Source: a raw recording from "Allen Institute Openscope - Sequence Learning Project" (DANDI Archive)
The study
Head-fixed mice on a wheel passively watch three 2 s greyscale natural movie clips (A, B, C) while multi-plane two-photon imaging covers four visual cortical areas at two depths each. Random-order sessions come before and after training with fixed A-B-C order. The study asks whether cortical neurons come to predict a learned sequence.

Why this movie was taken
One of many routine recordings, not chosen for its content; a random-order session with three earlier training sessions on record. Awake male mouse, 137 days, Cux2-CreERT2;Camk2a-tTA;Ai93; GCaMP6f in upper-layer excitatory neurons brightens when a cell fires. Posteromedial visual cortex (PM), 265 µm deep, one plane. Left: fluorescence; right: same field as dF/F against each pixel's clip median, 0% black to +41% white; flickering speckle is noise. 142 frames, 0-59.32 s, about 0.42 s apart (4 raw frames averaged), 9 min into the session; 1.19 µm pixels; motion-corrected, smoothed. Onsets (s), back to back: C -1.2, grey 0.8, B 2.8, C 4.8, B 6.8, 8.8, C 10.8, grey 12.8, 14.8, 16.8, A 18.8, grey 20.8, C 22.8, A 24.8, grey 26.8, A 28.8, C 30.8, grey 32.8, B 34.8, A 36.8, 38.8, B 40.8, 42.8, 44.8, C 46.8, A 48.8, B 50.8, 52.8, grey 54.8, C 56.8, 58.8. Running (3 s means): 0-2 cm/s.

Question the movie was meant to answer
Which cells in this field change brightness, when, and does this relate to particular clips, grey screen or running?

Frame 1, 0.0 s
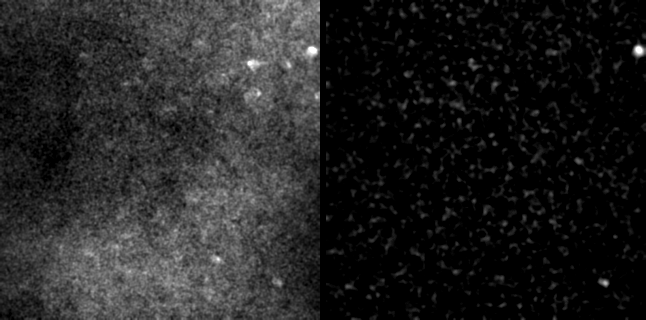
These are Cux2-lineage excitatory neurons of posteromedial visual cortex, a higher visual area that receives input from primary visual cortex and thalamus as well as feedback from other cortical areas. When one fires, calcium enters through voltage-gated channels and binds GCaMP6f, so its soma brightens within a fraction of a second and fades over roughly a second after a brief burst. Firing in upper-layer cortex is typically sparse, held down by local inhibition. This mouse has seen A-B-C in order; the random order now allows a test of whether cells follow the clip itself, its learned context, grey screen or the animal's state.

At this moment clip C has been on for 1.2 s and the mouse is nearly still. One neuron at the upper right edge of the field is strongly active, its compact soma well above its own median, and a smaller source near the lower right corner is weakly raised. A few other somata, including a ring-shaped one with a dark nucleus, are visible in fluorescence but sit near their medians, so their brightness probably reflects resting calcium or indicator level rather than current firing. Most of the tissue is diffuse neuropil without detectable events. One frame cannot say whether C drives the active cell.

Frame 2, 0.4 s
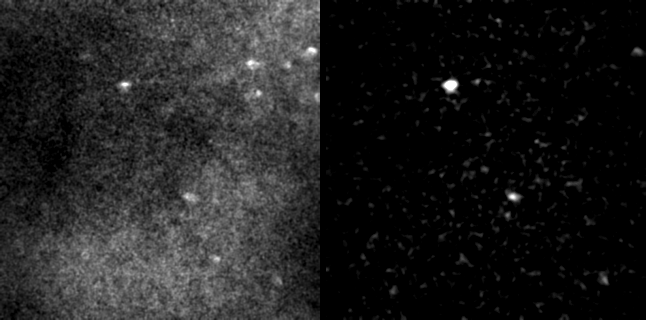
Activity has passed to different neurons while clip C is still on, now about 1.6 s in. A soma in the upper left of the field and a weaker one just below the centre have both risen from baseline within a single 0.4 s sample. A jump that fast points to a short burst of spikes in each, with calcium entering faster than it can be cleared. The upper-right edge neuron has meanwhile dropped to a faint residue. Its firing has probably stopped or slowed sharply, leaving calcium to be pumped out and GCaMP6f to unbind. The lower-right source is also dimmer.

The neuropil shows no matching rise, so this is sparse firing by individual cells, not a field-wide surge in drive or arousal. The staggered timing would fit cells tuned to different moments of the movie, but spontaneous firing would look the same. Later presentations of C, starting at 4.8 s, can test whether these cells fire again at the same phase.

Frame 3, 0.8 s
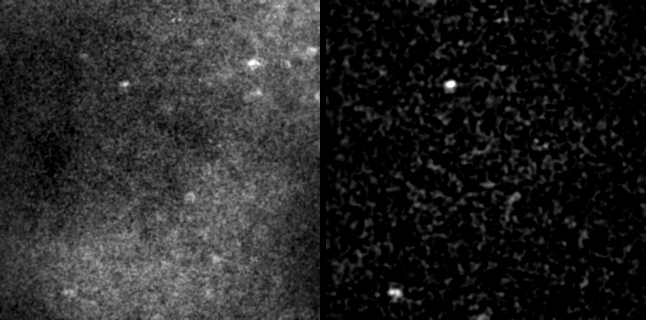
Activity is still moving between single neurons as clip C gives way to grey. The upper-left soma remains well above its median, though its raised area has shrunk, so it is probably past its peak, with perhaps some continued firing. The cell just below the centre has fallen almost to baseline within one sample. That fits GCaMP6f after only a few spikes, as calcium is buffered and pumped out. The upper-right edge neuron is no longer distinguishable.

A new neuron near the lower left has become active. A faint spot, barely above noise, was already there at 0.4 s, so its firing may have begun late in C. Grey has only just started, leaving little time for visual delay and indicator rise, so a response to clip offset is less likely but not excluded. The surrounding speckle is slightly denser, too weak and diffuse to call a neuropil response.

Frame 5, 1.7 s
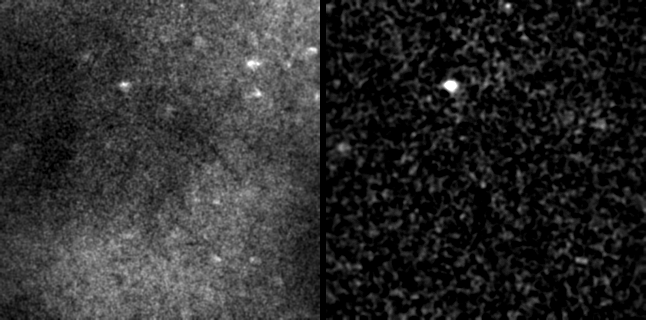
The upper-left neuron has fired again, this time with the screen grey. Its first signal had decayed to a weak residue by 1.3 s, then by 1.7 s the same soma was brighter over a larger area than at 0.8 s, so this is a fresh calcium rise, not a slow tail of the first. It probably reflects a second burst about 0.5 to 0.9 s after clip C ended. That makes firing tied only to C less likely, while an offset response or spontaneous bursting remains possible. The first signal roughly halved and then fell to a third in successive samples (about 80, 44 and 15% above median), a decay that a brief burst reported by GCaMP6f can give.

The lower-left neuron decayed through 1.3 s towards baseline, and the ring-shaped soma just below the centre, which fired at 0.4 s, has also returned to rest. A lower-right cell rose weakly at 1.3 s and is already fading. Activity therefore stays sparse in grey. The background is slightly brighter than late in C, but evenly so in dim and bright tissue, which does not look like neuropil firing.

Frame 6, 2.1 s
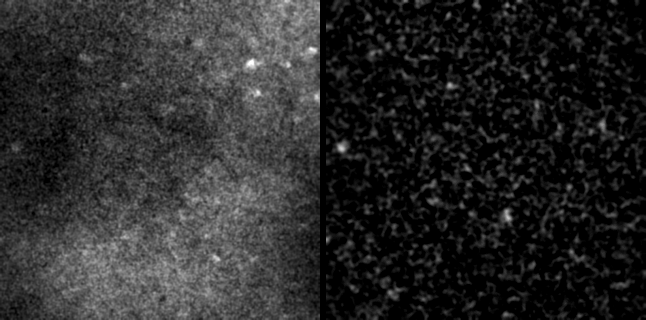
Firing has moved on again during grey. The upper-left neuron has stopped or nearly stopped, dropping from a signal above the top of the dF/F scale to a faint residue in one 0.4 s sample. A remnant at the same soma fits calcium extrusion and GCaMP6f unbinding after a brief burst.

Meanwhile a neuron at the left edge, only faintly raised at 1.7 s, has brightened further and is now also faintly visible in raw fluorescence. It is probably still adding spikes, or has just finished a short burst, about 1.3 s into grey. That is late for a simple response to clip offset, making spontaneous or internally driven firing more likely, though one event cannot settle it. A weaker source below the centre has also risen, but only modestly above noise. The neuropil stays flat, so there is no sign of a shared grey-screen response.

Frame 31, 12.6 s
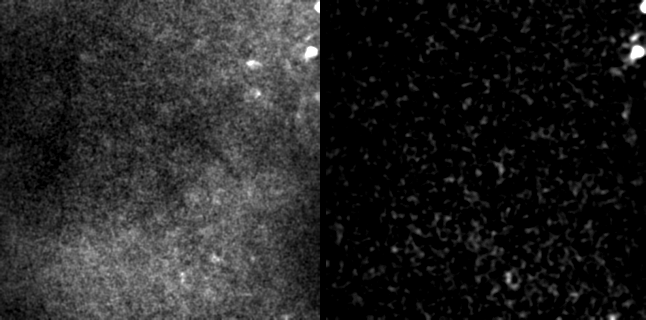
Two neurons at the upper right edge are now firing strongly, 1.8 s into another C. The corner cell lit up by 11.4 s, about 0.6 s after C began, and has stayed bright, suggesting sustained firing. The cell just below it had been weakly raised since 10.1 s, late in the preceding B, then went off the top of the dF/F scale by 12.2 s. Fine branches around it brightened too, then partly faded while the soma stayed high. They are probably dendrites, where calcium enters with back-propagating spikes and clears faster than in the soma.

This lower cell lies within about 3 µm of the edge neuron that was active 1.2 s into the first C, so it is almost certainly the same neuron. It stayed silent through the C at 4.8 s, however, as did the corner cell and indeed the whole field, so C alone is not enough to drive either, and the weak activity in B suggests the neuron was already becoming excitable before C began. The upper-left neuron, active 1.6 s into the first C, is silent at the matching phase now, which weakens the case for reliable C tuning there. Near the bottom, a ring-shaped soma has risen weakly. Firing remains sparse.

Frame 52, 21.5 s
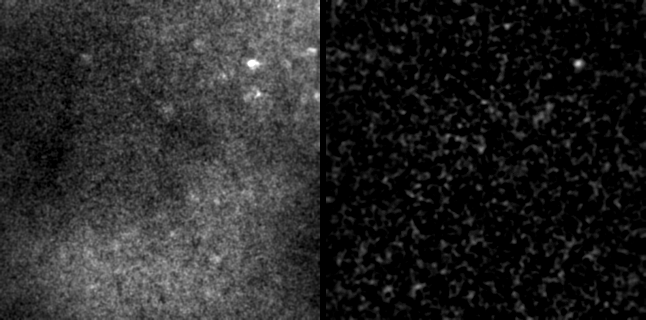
A neuron inside the upper right edge has just finished a strong burst during clip A and is recovering in grey. It was already bright 0.6 s into A. By 19.8 s, thin processes on both sides of its soma had lit up, probably proximal dendrites in the plane, carrying calcium from back-propagating spikes or local synaptic input. They faded by 20.6 s, just before A ended, while the soma stayed above the dF/F scale and then fell to a weak residue by 21.5 s. Firing therefore probably slowed before grey began, with the small, thin dendrites clearing calcium faster than the soma.

This soma was visible but near its median at 12.6 s, so resting brightness did not mark it as active. The two edge neurons active in C are now quiet. A response to A is plausible, but A followed 6 s of grey, so a general response to returning visual input, or spontaneous firing, remains possible. The A at 24.8 s, following C, will help separate these. No neuropil surge accompanies the burst.

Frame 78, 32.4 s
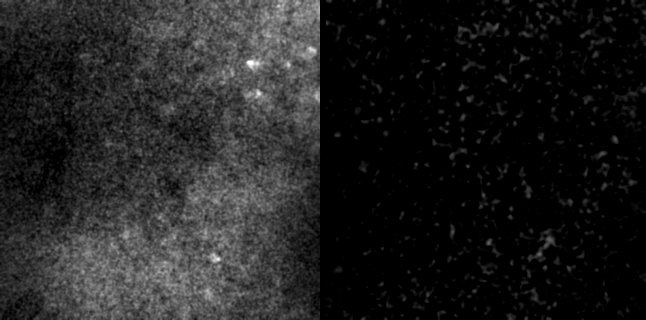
A scattered group of neurons fired around the change from grey to C at 22.8 s, after which the field has become quiet again. Sources at the left border and on the right side of the field rose from about 22 s, still in grey, and by 23.1 s about seven were raised together. The whole field brightened from 22.3 to 23.1 s too, beginning before C and exceeding the rise in earlier Cs, during the first stretch in which the wheel moved at all (mean 2 cm/s, 21 to 24 s). A small change in arousal may have recruited both cells and neuropil. Depth movement or blood flow is also possible, since inert GFP brightens by about 1% when mice start to run [PMC12119086].

The neuron inside the upper right edge rose only weakly, at 24.4 s in late C, and did not burst in A at 24.8 or 28.8 s, so its large burst is not simple A tuning. Two neurons just right of and below the centre and one at the right edge fired together at 26.9 s, as A gave way to grey. By 32.4 s, 1.6 s into C, the upper-right edge and upper-left neurons have stayed silent in this C as well. The faint rise early in this C added as much light to dim as to bright tissue, pointing to stray screen light from the clip.

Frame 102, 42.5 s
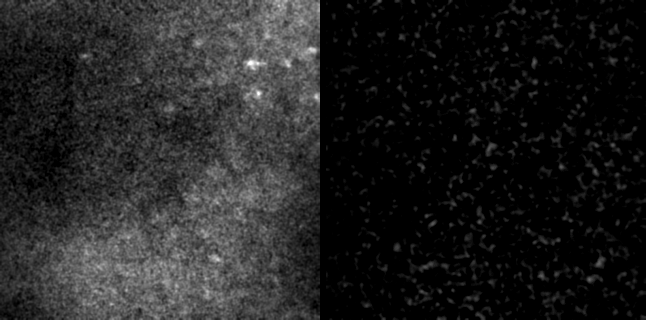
Two neurons fired early in clip B, and their calcium has largely cleared before the clip ends. A lower-right soma and one at the upper right edge were at baseline at 40.8 s, as B began, but bright by 41.2 s, consistent with short bursts at a visual latency. The edge cell peaked at 41.7 s and was nearly gone by 42.5 s. The lower-right cell faded later, leaving a weak residue now, so it probably fired longer or carried more calcium. Before them, single neurons took turns: two below the centre and lower left in grey (33.2 to 34.5 s), a lower-right cell around the start of B (35.3 s), one inside the upper right in A (37.9 to 38.7 s) and one at the right edge in the next A (39.5 s). Neither of the last two fired in both As, so the same clip engaged different cells.

Signal also rose across almost the whole field by 41.2 s and collapsed by 42.5 s. The rise added the same absolute brightness to dim and bright tissue, had accompanied every earlier B at about the same phase, and has the same time course in another area and another mouse. Stray light from B's brighter scenes, a known contaminant of two-photon recordings [PMC12119086], explains this better than neuropil drive or depth movement.

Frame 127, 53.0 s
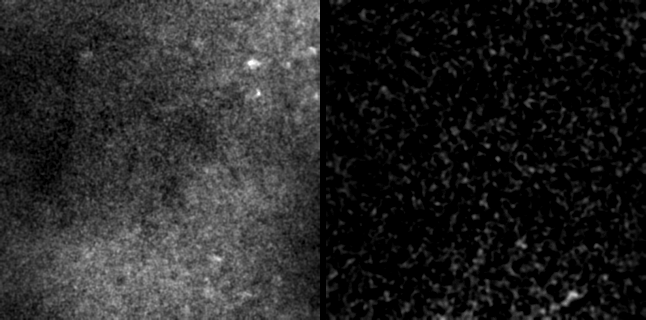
A run of neurons fired in turn during the two Bs from 42.8 to 46.8 s, while the mouse was still. A right-hand soma lit up by 43.3 s together with a long thin process, probably a dendrite in the plane, and an upper-right cell followed at 43.8 to 44.6 s. In the next B, two lower-right neurons and smaller sources joined, and one of the pair stayed raised from 44.6 to 46.7 s, suggesting sustained firing. These main cells had been silent in the B at 40.8 s and are silent again in the B at 50.8 s, so B alone does not drive them. One small lower-right source, active at 43.3 to 43.8 s, had also fired at 9.7 to 10.1 s, again in a B that followed another B. A repeat-dependent response is possible, but two events are too few to tell.

An upper-right neuron fired in the A at 48.8 s, reaching the top of the dF/F scale by 50.1 s, and was nearly gone by 51.3 s. The lower-right soma active in the 40.8 s B shows no response to B here. Nearby, an elongated source, probably a dendrite or small soma with its process, lit up by 52.6 s, before this new B began, and is brighter now. The field-wide rise recurs at its usual phase of each B and drops within one sample, as stray screen light would.

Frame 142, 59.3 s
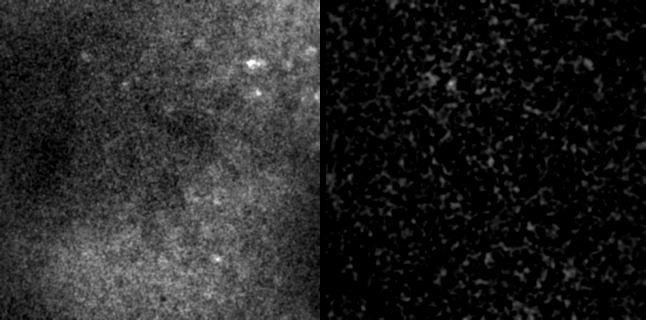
Several neurons fire in a staggered run that starts in grey and continues into C, then quieten as C repeats. Two cells near the bottom fired in grey and peaked at 56.4 s. A neuron above and right of centre was weakly raised by then and strongly raised at 56.8 s, just as C began, too early for C to have triggered it. A right-edge cell rose at 57.2 s, peaked at 57.6 s and cleared quickly. By 58.1 s an upper-right soma, with surrounding signal probably from its dendrites, a lower-right soma and one below centre had joined. Most calcium has cleared by 59.3 s, leaving weak sources left of the upper midline, one of them at the upper-left neuron. Earlier, in the B at 52.8 s, the small lower-right source and its neighbour fired again.

The cells of the first C are quiet 0.5 s into the second, so C's opening scene alone is not enough. The wheel moved slightly again (means of 1 to 2 cm/s from 54 s), so a small rise in arousal may contribute, although in other work running often lowers average activity in PM [PMC8967903]. Spontaneous firing remains possible. The field-wide rise peaked at 57.6 s, larger and later than in other Cs and stronger in bright tissue, so it exceeds the usual stray light from C. Neuropil activity, blood flow or depth movement could supply the excess.

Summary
Upper-layer excitatory neurons in PM fire in brief, sparse bursts. Each burst lets calcium in, and GCaMP6f brightens until calcium is pumped out, usually within one to two seconds. Activity passed between single neurons, with fuller episodes near 23, 43 to 46 and 56 to 58 s. The upper-left neuron fired late in C (0.4 s), again in grey (1.7 s), and weakly at 59 s. One upper-right edge neuron fired in C at 0.0 and 12.6 s.

The kymograph follows the neuron inside the upper right edge. Its one large burst lasted from about 19 to 22 s, mostly in A, with weaker rises near 24.4 s (late C) and 54 s (late B); the signal near 58 s belongs to a neighbour about 10 µm away. A neighbouring soma fired once, at about 38 s in A. The field-wide rises and falls repeat with each clip (bright in B, dim in A and late C) and add equally to dim and bright tissue, so they are mostly stray screen light. Excess rises near 22 to 23 s and 57 to 58 s are not explained that way.

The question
Partly. The movie shows clearly which cells brighten and when, but not reliable tuning. The kymograph neuron's burst did not recur in any of five later As. The upper-right edge soma fired in two of seven Cs. A small lower-right source fired in three of nine Bs and nothing else. The left-edge neuron was raised, sometimes weakly, in five of eight grey periods, but also around 46 s in B. With so many cells and so few repeats, these are leads only. Running was nearly absent, but the three 3 s windows with any wheel movement (1 to 2 cm/s) had the most active sources on average. This suggests an arousal link without proving one, because 45 to 48 s was almost as busy while the mouse was still.

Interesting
1. The kymograph neuron fired far more strongly after 6 s of grey than at any other time. Prolonged grey may relieve adaptation or inhibition, but one large burst makes this a low-confidence guess. Presenting each clip after varied grey durations, with many repeats, would test it.

2. The small lower-right source fired in three of the four Bs that followed another B (near 10, 43.5 and 53.5 s) and in none of the other five. It may signal an unexpected repeat after A-B-C training, but it was picked out afterwards (low confidence). Comparing repeats and changes of every clip, before and after training, would test it. The edge neuron does not support a trained-order effect: it fired in only one of three B-to-C transitions.

3. Thin processes beside active somata brightened and cleared before the soma at 12.6 s and around 20 s. They are probably dendrites, where a high surface-to-volume ratio speeds calcium decay [PMC2034355]. I am moderately confident of that identity, less so of the cause, since movement in depth could also hide thin processes. Faster imaging of sparsely labelled cells with a calcium-insensitive marker would test both.

